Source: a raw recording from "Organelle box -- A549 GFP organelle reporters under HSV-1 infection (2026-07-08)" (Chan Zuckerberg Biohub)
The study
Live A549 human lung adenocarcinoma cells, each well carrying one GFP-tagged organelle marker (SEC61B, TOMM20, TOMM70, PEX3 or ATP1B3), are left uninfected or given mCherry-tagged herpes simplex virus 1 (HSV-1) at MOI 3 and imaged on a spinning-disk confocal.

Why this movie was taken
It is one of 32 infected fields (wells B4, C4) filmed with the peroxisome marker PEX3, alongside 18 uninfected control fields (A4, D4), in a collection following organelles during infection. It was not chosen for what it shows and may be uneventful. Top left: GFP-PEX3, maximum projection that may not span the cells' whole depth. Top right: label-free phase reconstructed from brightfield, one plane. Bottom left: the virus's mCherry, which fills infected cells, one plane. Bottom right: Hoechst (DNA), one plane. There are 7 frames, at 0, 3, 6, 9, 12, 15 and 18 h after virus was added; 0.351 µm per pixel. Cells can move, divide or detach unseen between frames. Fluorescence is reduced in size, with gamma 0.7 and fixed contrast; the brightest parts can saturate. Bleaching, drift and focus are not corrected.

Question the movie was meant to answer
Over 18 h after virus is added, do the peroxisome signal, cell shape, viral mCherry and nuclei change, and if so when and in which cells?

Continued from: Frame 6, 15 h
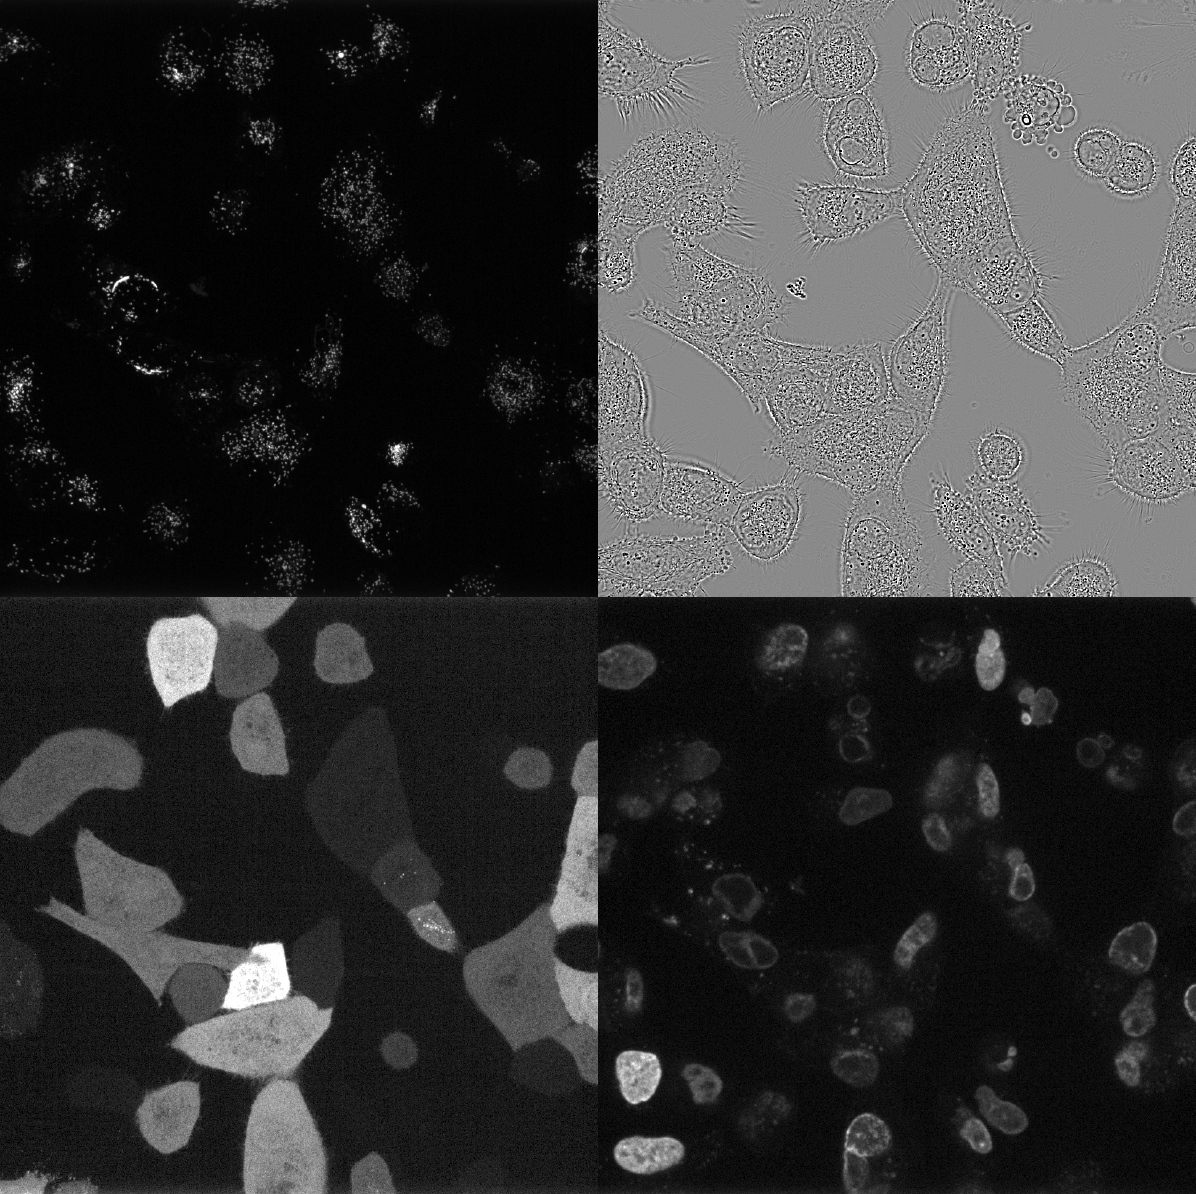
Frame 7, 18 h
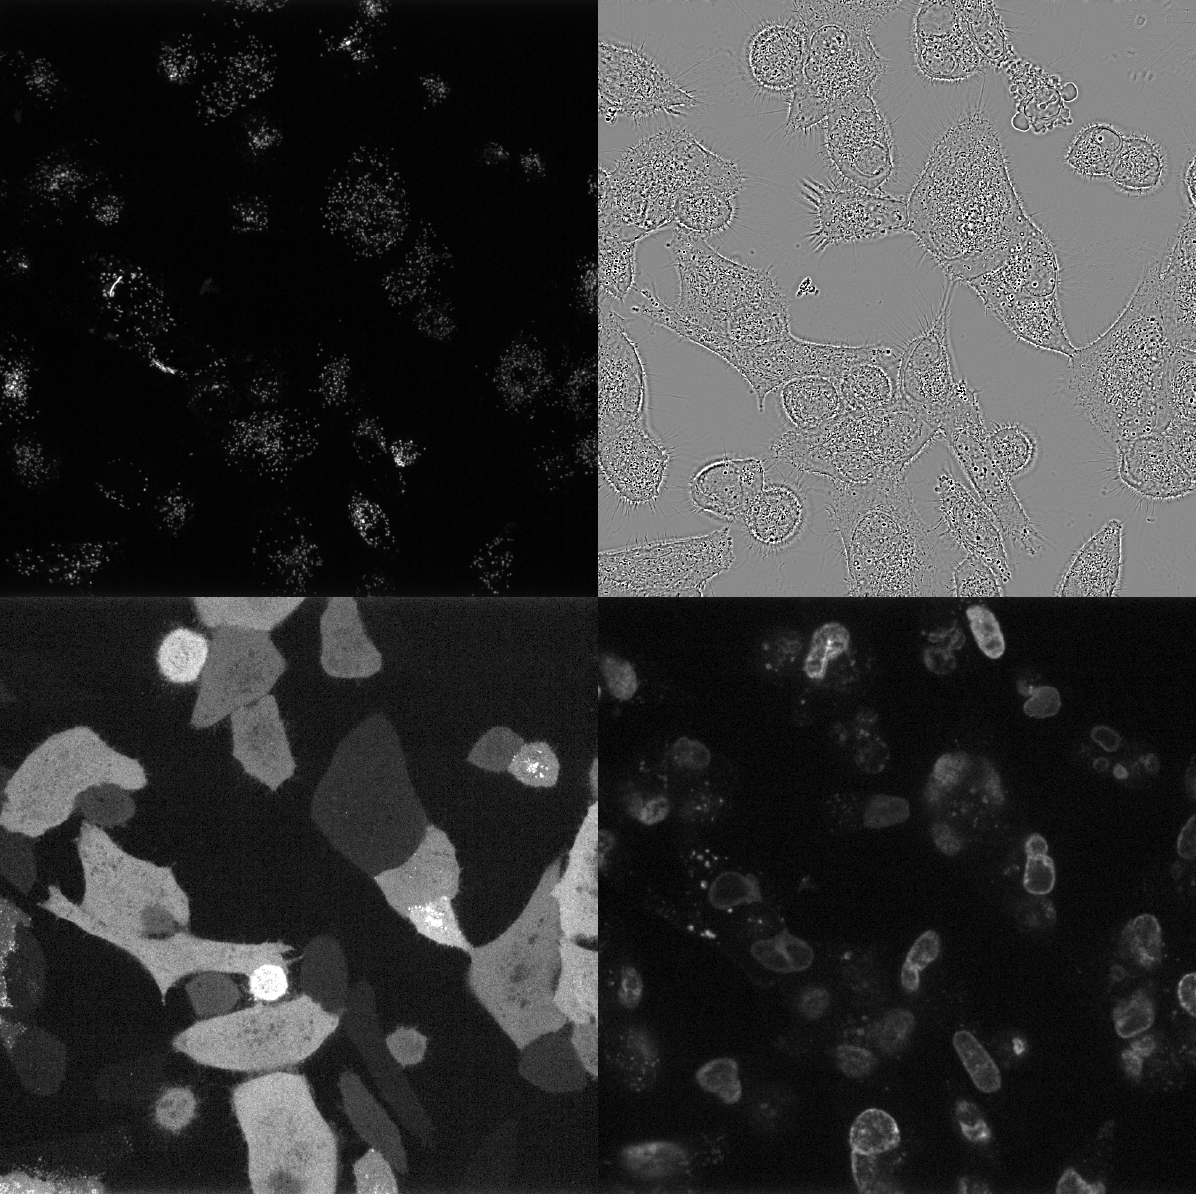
Infection is now near its end state here: well over 30 cells show mCherry, including elongated cells in the lower centre that were faint at most at 15 h. The two brightest cells, which were still polygonal at 15 h, have rounded into small balls without leaving the layer. One of them is the early neighbour that had rounded at 6 h and later flattened, so its first rounding was reversible. Their high expression preceded this rounding, so thickness alone did not make them bright; late viral damage to the cytoskeleton and adhesion is the probable cause.

The doublet's dimmer half is now clearly positive, supporting two cells at different stages. Its partner has acquired bright mCherry puncta, and the small punctate cell's spots have enlarged and merged, consistent with accumulating assemblies or lysosomal fluorescent protein. The blebbing cell remains negative and attached, with fewer, larger blebs and cytoplasm drawn out toward its neighbour, so the cause of its state is unresolved.

The PEX3 arcs have shortened into compact bars beside their hollowed nuclei, perhaps clustered peroxisomes. Elsewhere puncta remain separate but dimmer and fewer: PEX3 signal ends near 35 to 40% of its 0 h level, whereas uninfected fields keep theirs.

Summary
HSV-1 infection takes over an A549 layer cell by cell. At 0 and 3 h no mCherry is detectable; peroxisomes are mostly perinuclear puncta, and many nuclei are already lobed. One cell is compact by 3 h. By 6 h a rounded cell at its site shows weak mCherry and its rounded neighbour a trace, while gaps and retraction fibres show the layer losing adhesion or gaining contractile tension. Positive cells rise to about 12 at 9 h, 20 to 26 at 12 h, about 30 at 15 h and well over 30 at 18 h, with individual cells starting late, plateauing or overtaking neighbours. This probably reflects differences in entry time, viral dose and cell state. From 9 h, and more often by 15 h, nuclei hollow and their DNA gathers at the rim, consistent with viral replication compartments pushing host chromatin outward, as described in other cells (PMC6832731). The two brightest cells at 15 h round up by 18 h, probably through late cytoskeletal damage. Peroxisomes cluster, disperse and regroup in individual cells, while total PEX3 signal falls steadily to 35 to 40% of its starting level.

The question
Largely answered. Viral mCherry is absent at 0 and 3 h, first detected at 6 h, then spreads asynchronously through most cells (9 to 18 h). Cell shape changes clearly: the layer covers almost the whole field at 0 h and about two thirds at 15 to 18 h, with late rounding at 18 h, but some cells contract before or without clear mCherry. PEX3 signal drops, with detectable puncta down about 40% from 12 h. Two other infected fields lose PEX3 similarly, whereas in three uninfected fields cells spread or multiply, keep their PEX3 and gain puncta. Bleaching alone therefore does not explain the loss. In other work HSV-1 increases peroxisome biogenesis (PMC9366835), which this marker does not show here. Viral host shutoff (PMC7925104), peroxisome turnover, or rounded cells extending beyond the projected depth could each contribute. Rim-weighted nuclei become more common at 9 to 18 h. Hoechst fades in uninfected cells too, though less, and lobed nuclei occur there as well, so neither is a viral sign by itself.

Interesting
1. PEX3 puncta around two neighbouring nuclei become bright arcs at 9 h, smooth lines at 15 h and compact bars at 18 h. Peroxisomes may be elongating or lining up along the nuclear envelope, or PEX3 may be entering other membranes. The change is clear, its nature uncertain. Imaging PMP70, catalase and lamin together, or electron microscopy, would distinguish these, and the first two would also show whether the overall PEX3 loss is a loss of peroxisomes.

2. mCherry forms bright puncta in a few cells at 15 and 18 h instead of only filling them. These could be viral protein assemblies or lysosomes storing acid-resistant mCherry. The puncta are certain, their identity is not. Co-staining LAMP1 and viral capsid would test this.

3. The mitotic cell at 6 h may have produced the later doublet, by way of the cell with many small nuclei at 9 h. If so, sister cells raised mCherry at different rates (at 15 h one was clearly positive and the other barely detectable), perhaps after unequal division of chromosomes or viral genomes. The lineage is a guess; imaging every few minutes with labelled viral genomes would test it.

